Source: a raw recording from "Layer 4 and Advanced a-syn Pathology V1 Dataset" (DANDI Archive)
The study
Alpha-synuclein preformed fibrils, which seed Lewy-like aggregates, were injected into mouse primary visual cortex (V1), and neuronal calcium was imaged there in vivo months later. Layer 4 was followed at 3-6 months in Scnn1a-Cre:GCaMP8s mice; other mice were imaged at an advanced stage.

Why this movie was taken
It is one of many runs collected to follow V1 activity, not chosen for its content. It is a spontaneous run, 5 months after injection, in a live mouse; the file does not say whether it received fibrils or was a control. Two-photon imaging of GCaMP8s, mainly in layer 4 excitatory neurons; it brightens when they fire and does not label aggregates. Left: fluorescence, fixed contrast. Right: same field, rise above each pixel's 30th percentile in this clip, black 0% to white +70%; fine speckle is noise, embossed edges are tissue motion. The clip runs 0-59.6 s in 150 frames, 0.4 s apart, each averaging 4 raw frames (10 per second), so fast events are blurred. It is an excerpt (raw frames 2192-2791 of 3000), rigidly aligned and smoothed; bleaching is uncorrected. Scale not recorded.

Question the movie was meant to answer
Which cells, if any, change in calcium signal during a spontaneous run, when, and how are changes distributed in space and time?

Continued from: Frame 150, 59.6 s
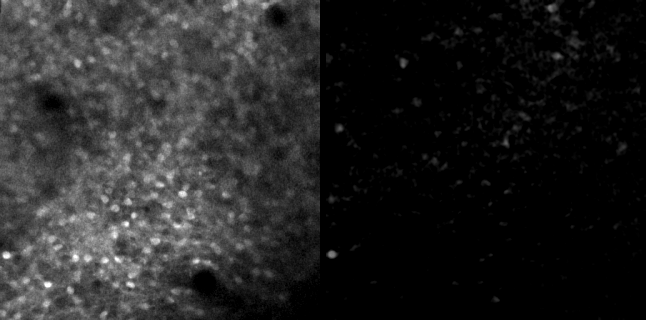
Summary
Layer 4 excitatory neurons in V1 normally combine thalamic and recurrent drive while inhibition limits joint firing; spikes admit calcium, which brightens GCaMP8s. Here a sparse, changing minority of somata fired, with no population-wide somatic burst. About fifteen to twenty sites were raised at 0 s, and the set had largely turned over by 11.2 s and again by 18.8 s. Some neurons flared for under a second, like a lower-left soma at 38.0 s. Others burst repeatedly, like the one left of the lower vessel at 10.8, 12.8 and 15.2 s, or stayed raised for many seconds, like the upper-right soma from about 33 to 45 s. Diffuse rises of about 10–15%, probably shared synaptic drive in dendrites and axons, came at 1.6, 3.6, 6.0, 10.0, 27.6, 28.8, 31.2, 34.4, 37.6, 40.0 and 43.6 s, with weaker ones at 21.2, 42.0, 51.6 and 56.4 s. Habitually bright somata kept their place and contrast through nearly all of these, so tissue movement, under a tenth of a soma's width, was a minor contributor, clearest at 56–58 s. The clip ended quietly, with one always-bright left-edge soma still raised. Nothing seen identifies aggregates or a fibril effect.

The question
The movie answers this for relative signal, not spike counts. Scattered individual somata throughout the field changed, inside and outside the dense patch, with mostly staggered timing. The clearest evidence comes from cells that stay in place against quiet neuropil: 11.2, 18.8, 33.2–33.6, 36.8, 44.4 and 57.6 s. The soma right of the lower vessel fired twice, at 3.6–4.4 and 10.0–12.8 s. Neuropil changes were broad and intermittent, but their weight shifted: the lower patch at 3.6 s, the upper right at 27.6 s, the lower half at 39.2 s, the right edge at 51.6 s. This variety argues against a uniform change in illumination, though bright somata often rose by the same fraction as neuropil, so out-of-focus light cannot be separated from weak somatic activity. In other work, V1 neuropil signals are shared over at least 200 µm, more than somatic ones (PMC5519560). Averaging blurs onsets, and without treatment identity no pathology conclusion follows; another run of this mouse and one of a second mouse show field-wide swings of similar size.

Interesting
First, neuropil peaks came about two seconds apart at 37.6, 40.0, 42.0 and 43.6 s, but at irregular intervals elsewhere, and the whole clip shows no two-second rhythm. This could be a chance run or a passing state of slow synaptic or arousal fluctuations. Confidence is low; raw-rate imaging with a calcium-independent reference, pupil and locomotion recording, and local field potential would separate these.

Second, some somata opposed the shared signal: two right of the patch rose at 33.2–33.6 s before the neuropil did, and one above and right of the left vessel peaked as neuropil collapsed at 57.6 s. They may have distinct inputs or weak coupling to the population. Confidence is moderate for firing, low for mechanism; measure soma–neuropil coupling across runs, then map inputs.

Third, one always-bright left-edge soma rose at about 11, 29–32 and 41 s and again from 58 s. Recurrent firing is enough to explain the rises, while its steady brightness could be high resting calcium or simply more indicator. Confidence is low; lifetime imaging of a calcium sensor and a co-expressed reference could test this, with later aggregate staining to test any link to pathology.

